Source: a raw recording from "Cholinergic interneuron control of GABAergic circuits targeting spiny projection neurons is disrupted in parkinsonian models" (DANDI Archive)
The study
The authors compare striatal circuits in control and Parkinson's-model mice, asking how cholinergic interneurons, which release acetylcholine, act on GABAergic interneurons that regulate spiny projection neurons.

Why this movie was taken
It is one of many repeated trials made to measure electrically evoked acetylcholine release in both groups; it was not chosen for what it shows. A 280 µm sagittal brain slice from a male C57BL/6 Parkinson's-model mouse (keyword: dopamine depletion) is imaged live by two-photon microscopy: mouse 2, slice 1, field 2, trial 3. GRAB-ACh3.0 is a membrane sensor that brightens when it binds extracellular acetylcholine. Left: fluorescence, fixed contrast. Right: dF/F against the 3 s before the pulse, -20% (black) to +150% (white). One electrical pulse is logged at 4.95 s, from a bipolar electrode outside the field. 192 frames run from 0 to 9.813 s, about 0.05 s apart. The scanned disc is 50 µm across (0.13 µm raw pixels, enlarged 3x); black corners and central dot are unscanned. Fine flicker is photon noise. Three-frame smoothing blurs onset timing slightly; spatial smoothing is heavier on the right. Motion and bleaching are uncorrected; orientation may be altered. Any drug present in this trial is not stated.

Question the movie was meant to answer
Does the acetylcholine signal in this field change around the pulse and, if so, when, where, how much and for how long?

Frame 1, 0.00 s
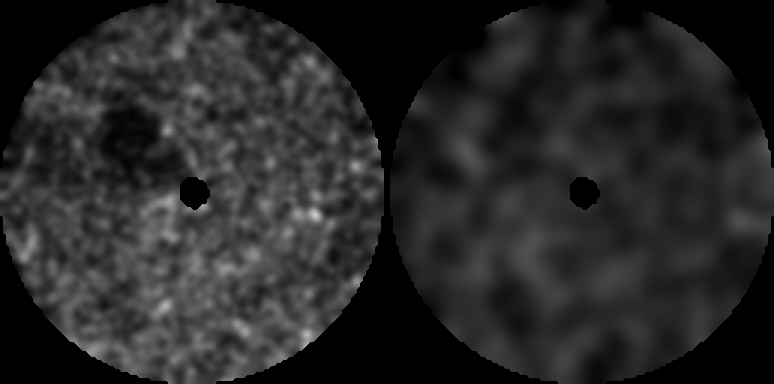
The striatal neuropil here is a dense weave of dendrites and axons, and GRAB-ACh3.0 on their membranes reports the acetylcholine reaching them. Sensor fluorescence fills most of the disc as fine mottling, while a rounded gap roughly 8 µm across excludes it. This gap is probably a cell body, perhaps of a spiny projection neuron, the commonest striatal cell, though a small vessel is possible.

In striatum, acetylcholine comes mainly from sparse cholinergic interneurons, whose huge axonal arbors blanket the tissue with release sites every few micrometres [PMC9142149]. Many fire spontaneously, even in slices, and acetylcholinesterase clears what they release quickly. Acetylcholine acts on muscarinic receptors and, on some GABAergic interneurons and dopamine axons, on nicotinic ones, so it can shape inhibition of projection neurons. Dopamine normally restrains cholinergic interneurons through D2 receptors; in this Parkinson's-model slice that brake may be weakened.

The pulse at 4.95 s will test how much acetylcholine local axons can release together, and how long it lasts. For now the tissue is unstimulated: dF/F averages about 5% above the reference window, with faint patches that photon noise can explain in a single frame. Because dF/F is relative to this slice's own baseline, it cannot reveal the resting acetylcholine level.

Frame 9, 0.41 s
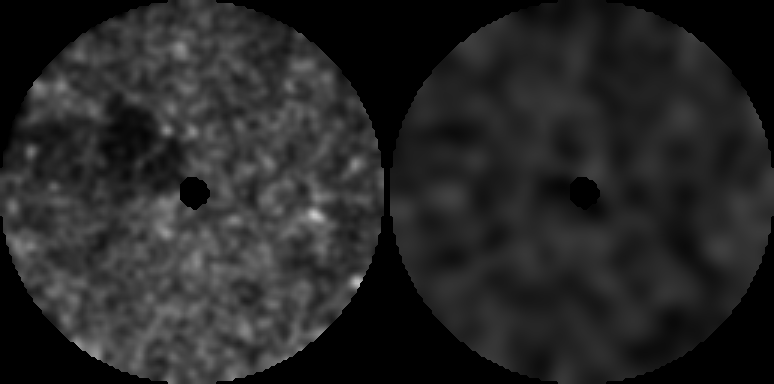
The striatal neuropil shows no detectable acetylcholine transient over these first 0.4 s. The whole field sits about 4-7% above the later reference level without a sharp rise or fall, a small uniform excess that is more likely unbleached sensor at the start of imaging than acetylcholine, though a slightly higher tone cannot be excluded. Weak dF/F patches appear in one place and are gone or elsewhere within a frame or two, as photon noise would make them. Cholinergic axons may still be releasing acetylcholine spontaneously, but any such release is either too small or local to rise above this noise, or steady enough to be part of the baseline.

The anatomy holds still. The gap persists, and a dimmer zone continues from it toward the nearby edge of the field, so the sensor-poor region is larger than the rounded gap alone. It could include a neighbouring cell body or a thick process, or a vessel running through the plane. A few bright spots on the opposite side also stay put, which suggests sensor-rich membrane, or perhaps autofluorescence, rather than brief release events.

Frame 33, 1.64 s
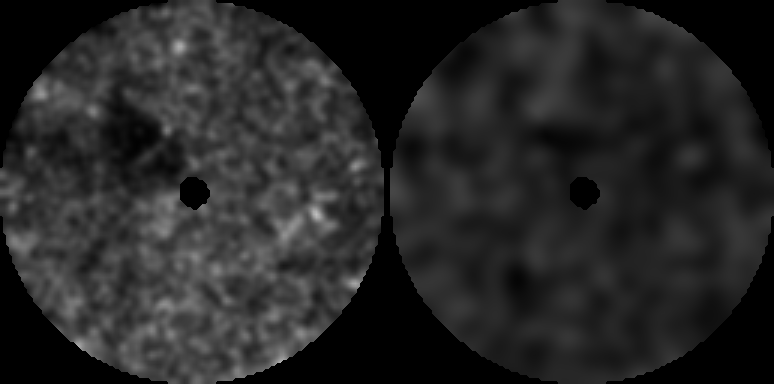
The striatal neuropil stays at rest, with no acetylcholine transient above the noise through 1.64 s. Faint dF/F patches, both brighter and darker, change place between sampled moments without building up or spreading, and those beside the sensor-poor gap are no more persistent than the rest.

In other slice recordings, cholinergic interneurons fire spontaneously at roughly one to a few spikes per second, so over 1.2 s the axons here have probably released acetylcholine several times. If they fire out of step and acetylcholinesterase clears each small release, the sensor would see a nearly steady tone rather than discrete events. A silent local arbor would look the same.

These frames precede the window used as baseline, which starts at about 1.95 s. Their dF/F averages about 2-4%, a little below the first frames, so the whole field is dimming slowly. Bleaching of GRAB-ACh3.0 explains such a smooth, uniform loss more simply than falling acetylcholine tone, and its size is worth remembering when judging the evoked response.

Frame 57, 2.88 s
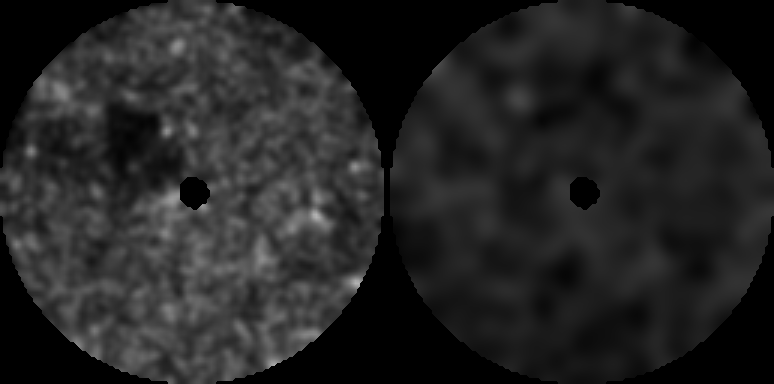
The striatal neuropil is still at rest through 2.88 s, with no field-wide or local acetylcholine transient standing out from the flicker. Faint bright dF/F spots appear near the border of the sensor-poor gap around 2.5-2.9 s, but they shift by a few micrometres between sampled moments and do not grow. A fixed release site should brighten repeatedly in one place, so noise over dim tissue, or slight movement of the gap's edge, explains them better.

The tissue has now entered the baseline window, so dF/F must average near zero here by construction. The informative part is the absence of excursions: local cholinergic axons show no synchronized spontaneous burst large enough to detect. Uncoordinated firing, cleared by acetylcholinesterase, could still continue unseen. The gap and bright spots hold their places, so a later widespread rise would be hard to blame on tissue drift.

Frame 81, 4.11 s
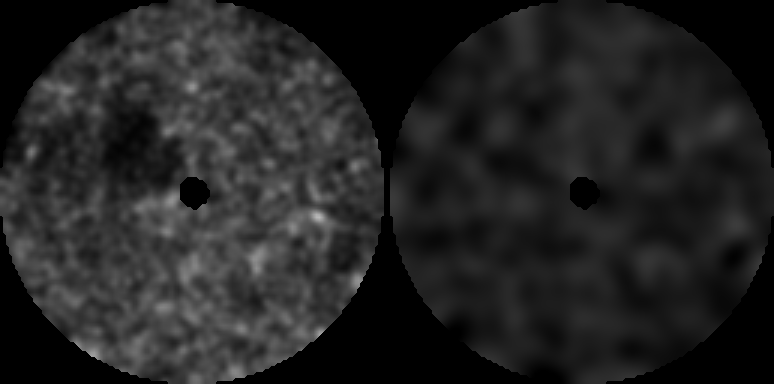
The striatal neuropil remains at its resting acetylcholine level through 4.11 s, less than a second before the pulse. Weak bright and dark dF/F patches still reshuffle between sampled moments. The darker streaks beside the sensor-poor gap near 3.5-3.7 s do not last, so they are no evidence of a local fall in acetylcholine. A shared pause in cholinergic firing should instead dim the sensor across the whole field as acetylcholinesterase clears the remaining transmitter, and no such dip appears, though a small one could hide in the noise or be absent if resting tone is low.

The bright spots opposite the gap recur in the same place, at times joining into an arc around a small rounded profile several micrometres wide. This fits sensor-rich membrane around a cell process or part of a cell body, but the outline is too noisy to identify. Its stability makes it a useful landmark for telling evoked release from tissue movement.

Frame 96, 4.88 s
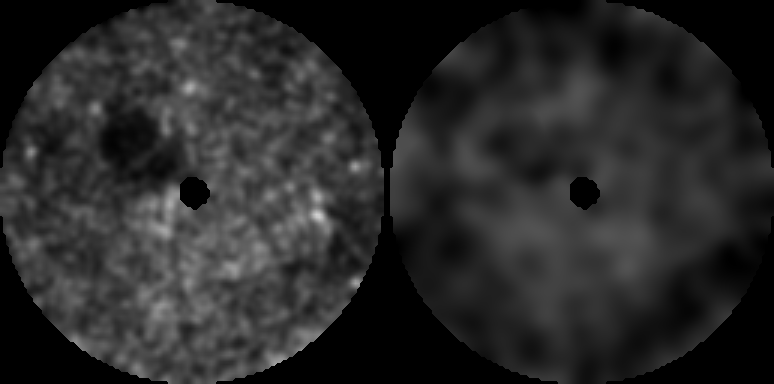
The neuropil gives its first coordinated acetylcholine signal of the recording at 4.88 s, after staying at rest through 4.83 s. GRAB-ACh3.0 brightens by roughly 15-25% across a broad central region, including membrane around the sensor-poor gap, while the gap interior and much of the rim stay near baseline. The gap and bright landmarks hold their places, so movement is an unlikely cause.

This is probably the start of evoked release: the pulse would fire many cholinergic axons together, and their pooled acetylcholine would reach sensor across tens of micrometres. The label precedes the logged pulse by 0.07 s, but three-frame smoothing can pull post-pulse signal back into it, so this is not good evidence for spontaneous release. The central bias is not yet a release hotspot either; if the disc is scanned in a spiral, centre and rim are sampled at different times. A rim that catches up next would support that explanation.

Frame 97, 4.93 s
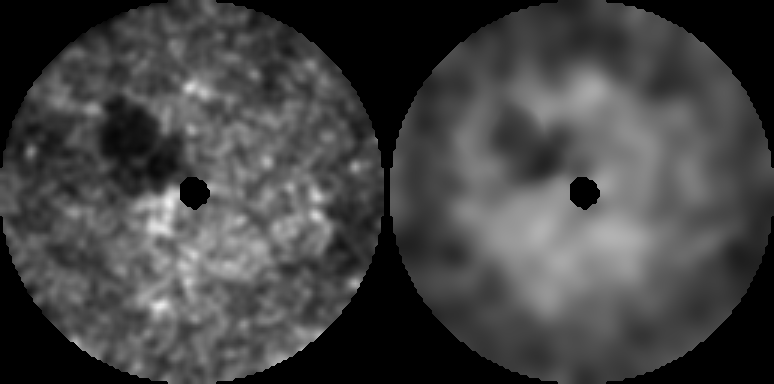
The neuropil's acetylcholine signal is climbing steeply. In one frame, dF/F across the central region goes from roughly 20-30% to 60-90%, and much of the rim rises to roughly 20-40%. Synchronous vesicle release from many cholinergic axons would produce such a broad rise, with no single point from which it spreads. The slope probably also reflects the time the sensor takes to respond, so it is not a direct readout of release rate. The label still falls just before the logged pulse, within the reach of the smoothing.

The rim now follows the centre by about a frame, which supports spiral-scan timing over a central hotspot, although a real difference is not excluded. Brighter patches in the centre could mark denser release sites or sensor expression.

The gap and an adjoining lobe toward the centre barely respond, so this signal comes from sensor-bearing membrane, not stray light. Two touching cell bodies, or a soma with a thick process, would fit that outline.

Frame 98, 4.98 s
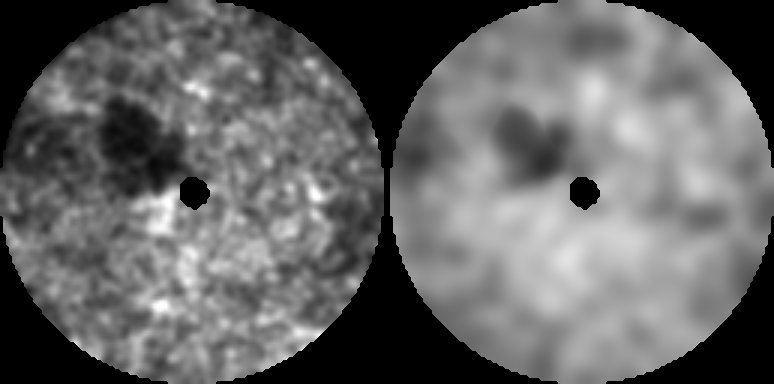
Acetylcholine now reaches sensor across essentially the whole field, consistent with many cholinergic axons releasing together. The central neuropil climbs from roughly 60-90% to 90-120% dF/F. Much of the rim gains more in this frame, reaching roughly 60-90%, so the difference between them narrows. That catch-up further supports scan timing as the main cause of the early central bias, rather than acetylcholine diffusing outward from a central source.

The response is broad but not uniform. The two-lobed gap stays at roughly 20-40%, and its small rise is probably signal from membrane above, below or beside it, mixed in by optical blur and smoothing. The brightest landmark opposite the gap also lags, at roughly 55% while neuropil about 3 µm away reaches 100%. It shines about twice as brightly as ordinary neuropil at rest, so lack of fluorescence cannot explain its weak fractional response; autofluorescence, or sensor that the released acetylcholine does not reach, would.

Release may already be over: sensor kinetics and frame smoothing can keep the signal rising after a brief burst. No clearance is visible yet.

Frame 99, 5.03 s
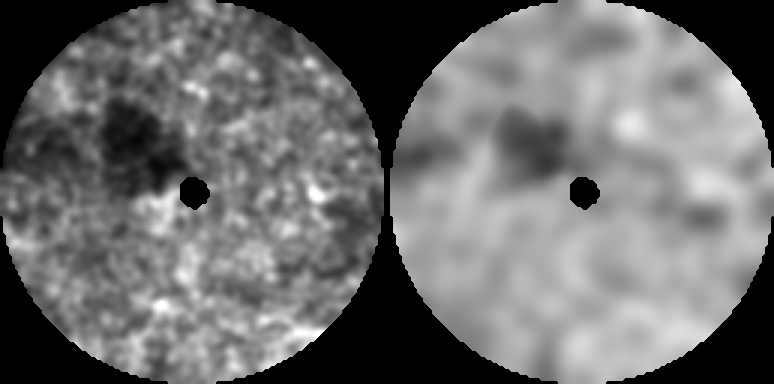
The evoked acetylcholine signal is at its field-wide peak. Central neuropil has begun to ease, from about 100% to 90% dF/F on average, while much of the rim rises from roughly 60-90% to about the same level. With the centre no longer brighter, the early central bias is better explained by scan timing than by a central release hotspot.

This brief plateau probably marks the point where sensor binding of acetylcholine is balanced by unbinding as the transmitter is cleared. It does not require continuing release, and it is too short to show a clearance rate.

Low responses persist in the two-lobed gap, at roughly 25-45%, and to a lesser degree in the dim zone running to the nearby edge, which fits cell bodies or processes with little sensor. The bright landmark opposite the gap remains near 60%, although a spot about 3 µm from it is among the strongest responders, at about 120%. Much of the landmark's own light is therefore probably autofluorescence or sensor shielded from released acetylcholine.

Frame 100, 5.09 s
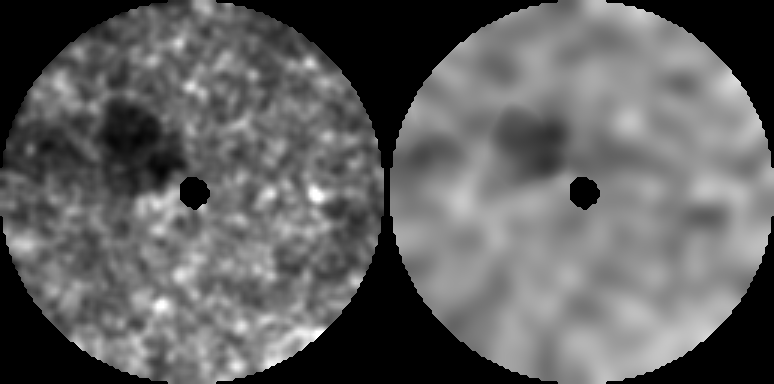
The neuropil's acetylcholine signal has turned over and is now falling, so clearance has begun to outweigh any release that continues. Central dF/F drops from roughly 90% to 60-85% in one frame, across too wide an area to be flicker. Acetylcholinesterase probably hydrolyses the transmitter around the axons while GRAB-ACh3.0 gives up what it had bound. The sensor's unbinding slows the visible decay, so free acetylcholine has probably fallen further than the signal shows. The peak was therefore brief, within about 0.1 s of the logged pulse, which argues against prolonged release at peak strength.

Parts of the rim remain brighter than the centre, at roughly 80-100%. Since the rim also rose later, scan timing explains this more simply than acetylcholine spreading outward.

The two-lobed gap stays low, as sensor-poor tissue should. The bright landmark also responds weakly, at about 50%, while its surroundings stay well above it, which again points to fluorescence that does not report acetylcholine.

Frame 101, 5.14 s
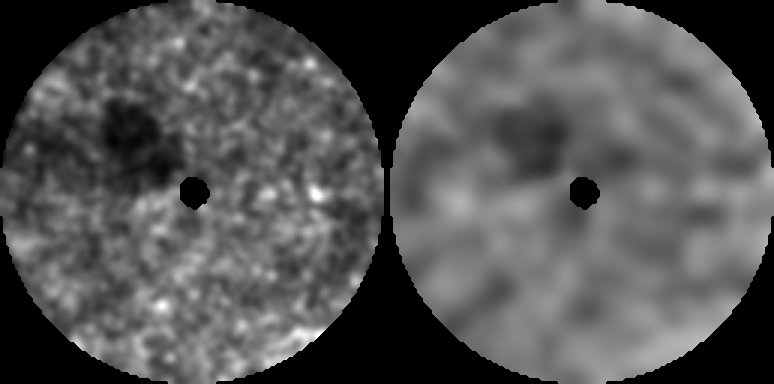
Clearance is now dominating across the whole neuropil, and the evoked acetylcholine signal keeps falling at much the same pace. Central dF/F drops from roughly 60-85% to 40-60% in this frame, while much of the rim declines to roughly 60-80%, still behind the centre as scan timing predicts. The loss is field-wide and does not retreat toward particular sites, as expected if acetylcholinesterase is distributed throughout the neuropil and breaks down transmitter close to where it is released. In other mouse striatal slices, a drug that inhibits this enzyme prolongs single-pulse GRAB-ACh3.0 signals without changing their peak [PMC13449880], so the enzyme probably sets part of this slope; GRAB-ACh3.0 unbinding could set the rest.

The bright landmark still responds less than its neighbours. This frame should share no raw images with 4.98 s, so its weak response is unlikely to be noise. New dim spots near the centre have no such history and may be noise. The two-lobed gap, at roughly 15-25%, fades along with its surroundings, consistent with blurred-in signal.

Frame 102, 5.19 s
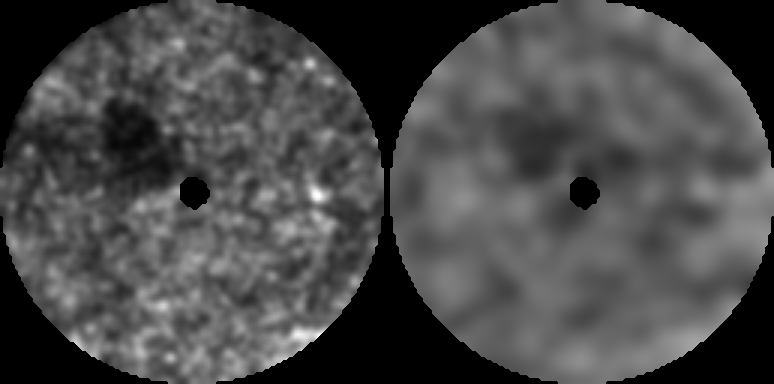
Clearance continues across the neuropil, and the acetylcholine signal loses less in each frame because less remains. Central dF/F slips from roughly 40-60% to 30-50%, a smaller step than the preceding two, and the field is now about half its peak only some 0.15 s after the plateau. The loss is again close to a quarter of what remained, as expected when acetylcholinesterase and diffusion remove a fraction of the free transmitter and GRAB-ACh3.0 unbinds in proportion to what is still bound. It gives no sign of a second wave of release.

Much of the rim has dropped to roughly 40-60%, though one stretch on the far side from the gap remains near 70-85%. Scan timing may explain part of this; stronger local release or slower clearance there is possible, and its later decay would help distinguish them.

The two-lobed gap has fallen to roughly 15-25%, in step with its surroundings. Dim spots near the centre recur in place, but these neighbouring images share raw frames, so noise remains possible.

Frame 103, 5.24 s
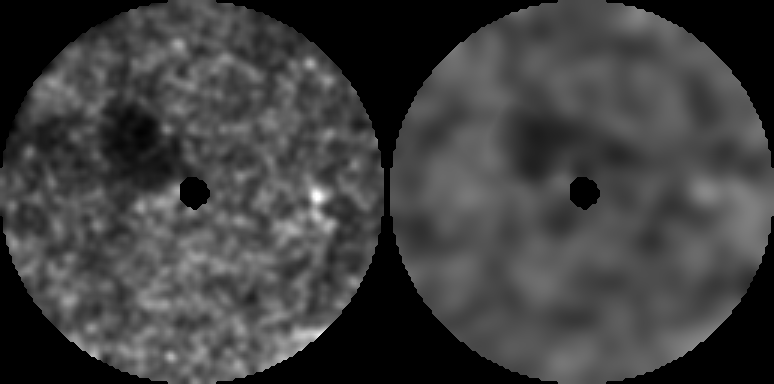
Acetylcholine clearance continues at an unchanged fractional rate across the neuropil. Central dF/F eases from roughly 30-50% to 25-40% and much of the rim falls to roughly 30-50%, again losing about a quarter of what was left. The steps shrink only because the signal does, so there is no separate slow phase that would suggest lingering acetylcholine. Acetylcholinesterase, diffusion and GRAB-ACh3.0 unbinding could each limit such a decay, and its shape alone does not say which does.

The bright rim stretch opposite the gap also declines, to roughly 55-65%, but still stands well above the rest of the rim, so slower local clearance or stronger release there remains possible.

The two-lobed gap still carries a weak signal of roughly 10-20%, fading with its surroundings as blurred-in light should. A low-response band runs from it past the centre into neuropil of ordinary baseline brightness, so missing sensor does not readily explain that extension; weaker release or noise could. The neuropil about 3 µm from the bright landmark remains elevated, near 60%, while the landmark itself, at about 35%, is no stronger than ordinary tissue, so its brightness is not a large acetylcholine response.

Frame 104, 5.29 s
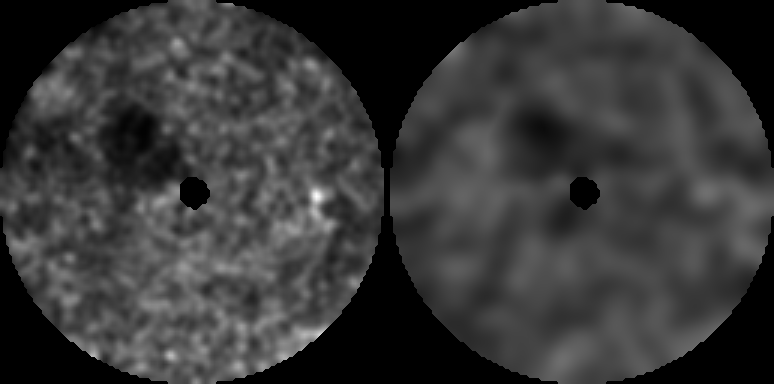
Acetylcholine clearance continues without changing its fractional rate. Central neuropil slips from roughly 25-40% to 15-30% dF/F and much of the rim to roughly 20-35%, so the tissue has lost nearly three quarters of its evoked signal within about 0.35 s of the pulse but is not yet back at rest. One exponential with a time constant near 0.2 s describes the whole fall so far. Removal of free acetylcholine by acetylcholinesterase and diffusion, filtered through GRAB-ACh3.0 unbinding, could produce it. No second release appears.

The rim stretch opposite the gap has fallen too, to roughly 40%, yet still exceeds the rest of the rim, so slower local clearance remains possible there. The bright landmark sits at about 25%, like ordinary neuropil, and the stronger signal is beside it.

The gap averages below 10%, and small parts of its core dip below baseline, probably noise over dim tissue rather than an acetylcholine fall. The low-response band running from it is less distinct, so weaker release along that path remains unproven.

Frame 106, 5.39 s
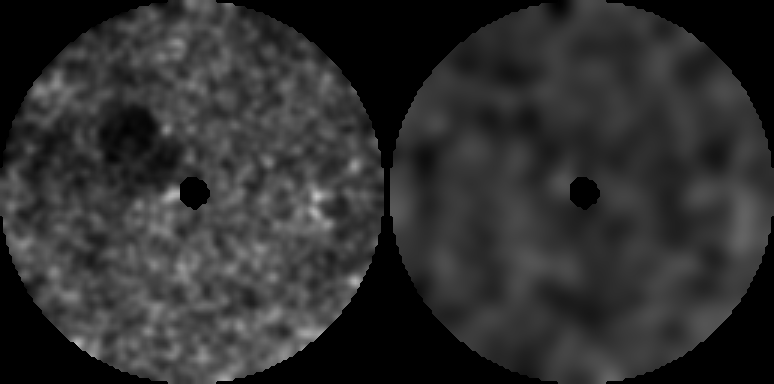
The neuropil is approaching rest, with most evoked acetylcholine signal gone about 0.45 s after the pulse. Central dF/F eases to roughly 10-20% over 0.1 s. The absolute fall looks shallow only because little is left: the fractional loss is much as before, as expected if clearance by acetylcholinesterase and diffusion, together with GRAB-ACh3.0 unbinding, runs its course without renewed release. No undershoot marks a pause in tonic cholinergic firing, though a later one is still possible.

The gap no longer stands out in dF/F because its surroundings have fallen toward its level, and its core is no longer clearly below baseline, which supports reading the earlier dip as noise. The low-response band has broken into scattered patches, further weakening the idea of reduced release along it.

A short rim stretch beyond the bright landmark remains at roughly 25-40%, about twice the rest of the rim. Scan timing should delay the whole rim alike, so it does not readily explain this difference; slower local clearance, stronger release or noise over this rather dim tissue could.

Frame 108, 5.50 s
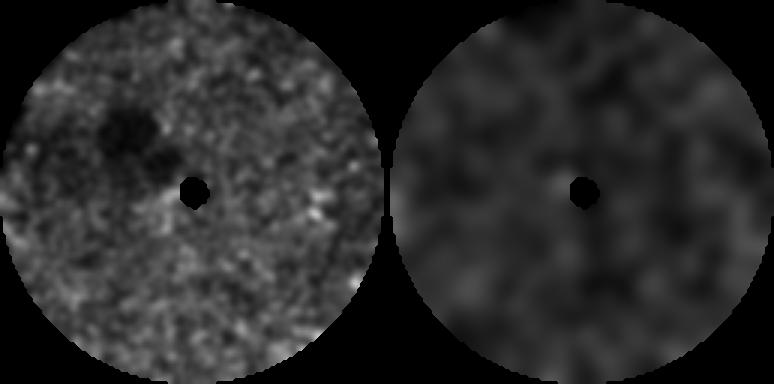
The neuropil has nearly returned to its resting acetylcholine level about 0.55 s after the pulse. Central dF/F slides from roughly 10-25% to 0-15%, so any remaining evoked signal is becoming hard to separate from flicker. This last small loss fits GRAB-ACh3.0 releasing its remaining acetylcholine after acetylcholinesterase has cleared most of the free transmitter. No second release or field-wide undershoot appears.

The rim stretch beyond the bright landmark persists through 5.45 s, then fades to roughly 15-25%. It has declined with the rest of the tissue, a little late, so it gives little support for a site of prolonged release.

One small spot between the gap's inner lobe and the unscanned centre stays at roughly 25-35% while its surroundings fall. Lingering acetylcholine is possible, but it borders sensor-poor tissue, where a slight shift of the lobe's edge or noise could produce the same gain. Persistence well beyond the smoothing, without decay, would favour movement.

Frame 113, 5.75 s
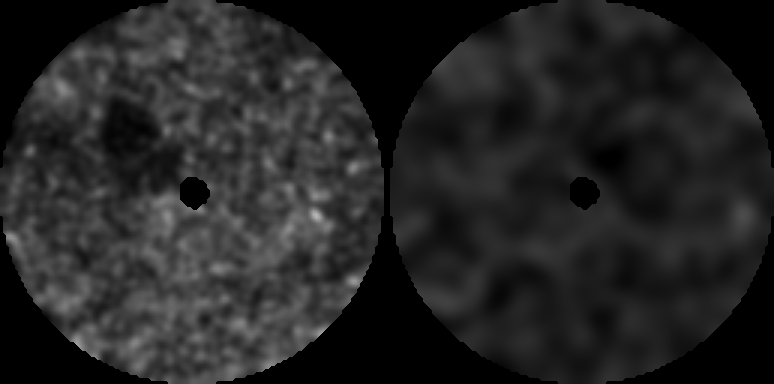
The neuropil is back at, or within noise of, its resting acetylcholine level by about 0.8 s after the pulse. Most of the field settles from roughly 0-15% to about -5 to +10% dF/F, as expected once acetylcholinesterase has cleared the transmitter and GRAB-ACh3.0 has unbound it. No second release appears. No field-wide undershoot appears either, so there is no sign of a shared pause in cholinergic firing deep enough to lower the signal, though low resting tone or noise could hide one.

The small spot beside the gap's inner lobe fades by 5.60-5.65 s, little longer than smoothing can stretch a noise fluctuation, which weakens the case for lasting movement. A dark patch near the centre at 5.75 s is new and has no history.

Beyond the bright landmark, small rim patches still reach roughly 20-30%. They change shape and place, so noise or slight movement near bright structures is as plausible as slow local clearance.

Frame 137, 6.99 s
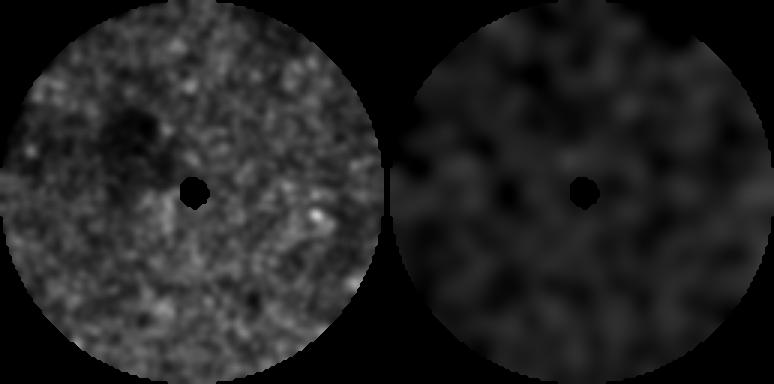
The neuropil stays at rest through 6.99 s, two seconds after the pulse, so the evoked acetylcholine signal was a single transient with no delayed second wave. Most of the field remains within roughly 10% of baseline, as expected if acetylcholinesterase has cleared the evoked transmitter and local cholinergic axons are silent or firing out of step again.

The rim patches beyond the bright landmark are no longer distinct by 6.17 s. A patch reaching roughly 20% in previously ordinary neuropil at 6.37 s is absent at 6.58 s. A spontaneous local release could look like this, but one appearance no stronger than other flicker is not evidence for it.

Dark rim patches at 6.99 s, some beside the dim zone, are too scattered for a shared cholinergic pause. The field average settles about 2% below baseline, continuing the slow dimming seen before the pulse, so mild bleaching explains it better than an acetylcholine undershoot. The gap and landmark hold their places.

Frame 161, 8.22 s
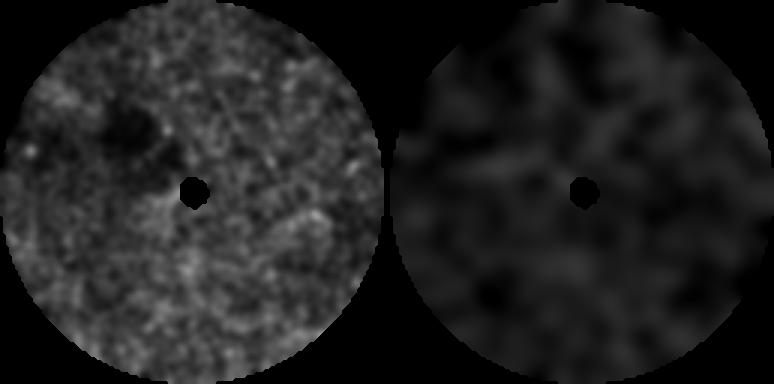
The neuropil remains at rest through 8.22 s, more than three seconds after the pulse, with no renewed or rebound acetylcholine release. Most of the field stays within roughly 10% of baseline, averaging about 3% below it as slow bleaching continues. Patches near 15-20% beside the sensor-poor gap and the unscanned centre at 7.60 s do not hold their form, and a faint streak below the gap at 8.22 s is no stronger than the flicker seen before the pulse.

One pulse therefore left no detectable lasting change in the acetylcholine signal here. Cholinergic axons have probably returned to sparse, unsynchronized firing or silence, with acetylcholinesterase keeping any release below detection. Whether they could release as much again is untested, because no second pulse is given.

The gap with its inner lobe and the bright arc opposite it are still in place, so the focal plane has not drifted substantially and a response is unlikely to be hidden through lost focus.

